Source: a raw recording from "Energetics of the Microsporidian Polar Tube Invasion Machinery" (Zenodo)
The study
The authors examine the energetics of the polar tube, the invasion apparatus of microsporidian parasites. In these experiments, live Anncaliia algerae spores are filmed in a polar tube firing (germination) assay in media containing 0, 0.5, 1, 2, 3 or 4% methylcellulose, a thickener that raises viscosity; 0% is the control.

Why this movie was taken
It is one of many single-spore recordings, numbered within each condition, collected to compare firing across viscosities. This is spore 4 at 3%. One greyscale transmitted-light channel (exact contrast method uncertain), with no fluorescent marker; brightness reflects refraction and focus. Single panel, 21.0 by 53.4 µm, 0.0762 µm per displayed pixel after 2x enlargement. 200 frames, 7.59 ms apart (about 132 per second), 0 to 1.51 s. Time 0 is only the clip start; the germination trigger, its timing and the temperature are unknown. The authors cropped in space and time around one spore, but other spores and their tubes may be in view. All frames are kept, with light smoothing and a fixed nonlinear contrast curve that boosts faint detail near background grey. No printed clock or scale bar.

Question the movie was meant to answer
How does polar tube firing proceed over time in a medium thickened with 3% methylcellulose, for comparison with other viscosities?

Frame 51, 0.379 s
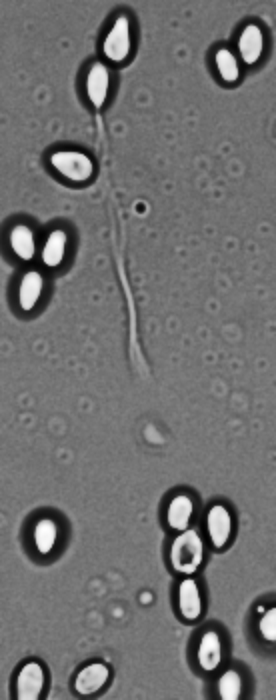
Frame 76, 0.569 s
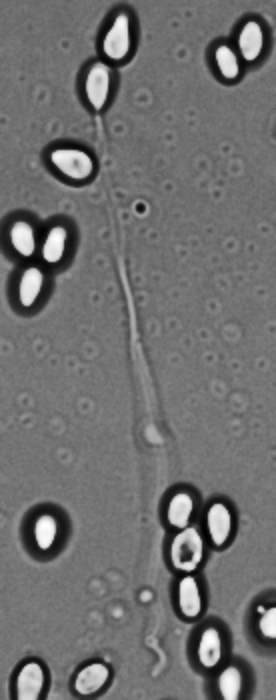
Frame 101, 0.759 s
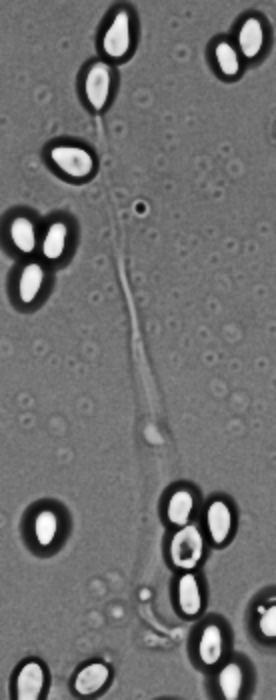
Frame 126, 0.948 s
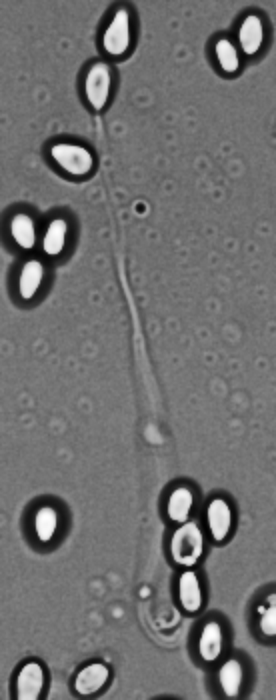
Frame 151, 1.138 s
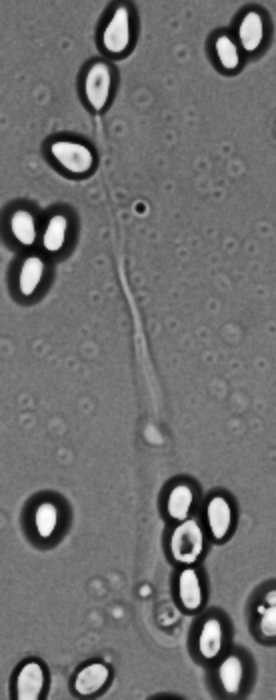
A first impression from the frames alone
The end folds by bowing sideways behind the tip while the tip itself retreats. Frames: the terminal segment first lies as a sinuous line pointing away from the spore (about 0.60 s). Its middle then bows toward the chain while the free end stays behind and draws back by a few µm, leaving a folded-back limb by 0.76 s. By eye its visible contour is roughly conserved during the fold. Knowledge: in eversion, new tube is added only at the tip, which should not by itself move finished shaft sideways or pull the tip back. Inference: this looks more like buckling or elastic recurling of finished tube than steering by tip growth, so the end of firing may be mechanically distinct from the extension phase. Out-of-plane motion could mimic part of it.

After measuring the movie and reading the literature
Parasite's fired tube ends by curling back
At the end of firing, the last few micrometres of this parasite's invasion tube bent into a hook or loop in all six movies examined, and in the two that were measured the visible tip moved back by 3 to 4 micrometres.

What could not be tested comes first. There is one focal plane and no mark on the tube, so depth, sliding of the shaft and the force behind the motion are unknown. One proposed test came out against the first reader: a bright bend on the tube did not travel back with the tip but stayed nearly still while the part beyond it shortened in projection.

Anncaliia algerae infects by firing a long thin tube thought to turn inside out, so that new tube appears only at the tip. In this firing the visible tip advances until frame 80 and then moves back 3.0-3.2 um in about 0.15 s (hand-guided traces agree). Tube behind the tip bows toward the spore chain, folds and later coils. Static specks and loose spores move too little to explain this. Contour rises from 7.2 to 7.8 um over frames 80-88, then reads 6.9 um at frame 92 as the connecting limb defocuses; later traces failed. The first reader's conserved contour is therefore supported only for the first part of the fold.

The tube end hooks or curls in 6 of 6 movies viewed, from about five acquisitions: four at 3%, one at 1% and one at 0% methylcellulose. Sideways motion of laid tube is visible in 5 of 6. Tip reversal was measured in only two, both at 3%. In the second, 3% spore 3, the tip moves about 4.2 um and end-to-end distance falls from 9.4 to 7.2 um, while contour dips to 10.1 and then rises to 12.8 um, so some added tube is possible. The sharp zigzag is unique to the main movie. One movie each at 0% and 1% shows that curling can occur there, not that viscosity has no effect.

Projection could produce part of the apparent retreat, since the end changes focus; it would not by itself produce the sideways motion. Traces used hand-chosen waypoints and, in part, three-frame averages; the tip reading used single frames. The clips are author-selected.

I favour curling of laid tube toward a preferred shape, about 55%. Buckling and out-of-plane tip growth remain open. Nothing here contradicts eversion.

The nearest paper opened, PMC7526891, already reports a wavy tube and a hooked end after full extension. What is left as new is how the hook forms: laid tube moving sideways with projected tip reversal. Two older studies that might describe it were not opened. Multi-plane imaging with a mark on the tube would decide.

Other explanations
(1) Compressive buckling by tube still being fed or pressurised against a slowed tip, about 18%. For: sharp zigzag, bow starting as the tip stalls, contour up 8% over f80-88. Against: hooks also in the one 0% movie with low drag; in spore 3 the hook broadens after tip advance stalls (about f57-60), although extension may not have ended. Not tested: whether the proximal shaft slides (no material marker). (2) Continued tip eversion out of plane plus tilt, the retreat being projection, about 14%. For: bead and limb defocus, contour rises in spore 3 (17%) and main (8%), bead nearly stationary while the distal part foreshortens. Against: laid tube moves sideways, which tip growth alone does not do; most of the spore 3 hook lies in plane. (3) Contact with or adhesion to the spore chain, about 7%: the apex ends beside the chain; but hooks form in open field elsewhere. (4) Shortening or re-inversion, about 6%: main contour drops 0.9 um over f88-92 and the bead-tip part shortens in place; but total contour does not fall over f80-88. (5) Drift: excluded as the cause (0.2 against 3.2 um).

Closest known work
PMC7526891 (opened, passages), Jaroenlak 2020, same species: Fig 4 caption says the tube emerges wavy, possibly a spiral, the waves flatten as cargo emerges, and after full extension the distal end is curved and hook-like, as previously described; the S10 caption says incomplete firings have straight ends. Same: wavy tube, hooked end after extension. Left as new: projected tip reversal, sideways motion of laid tube and their timing, which the passages read do not report; its 3% A. algerae shortening is measured 3 s after cargo. PMC10468886 (opened, passages): review, J-shaped hook at the A. algerae tip. PMC10931468 (opened, passages): V. necatrix elongation, stasis, refractory shortening; no terminal curling in the passages read. PMC10229552 (opened, passages): PTP4 and PTP7 at the A. algerae tube end, PTP3 absent there; mechanics not tested. Frixione 1992 and Takvorian 2020 are cited there but were not opened and may describe this.

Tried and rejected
Drift and flow: too small. Contour through f100: f94-100 traces discarded for a wrong route, f90-92 doubtful and lower. Fixed bend travelling with the tip: not seen, the bead stays nearly put. Axial sliding of the proximal shaft: no material marker, so undecided; lateral kymographs show a slow shift. Spore brightness as an emptying marker: slow, not timed to the fold. Automatic apex position: pinned to a static edge at every frame, discarded. Depth imaging: cannot be run on these files.

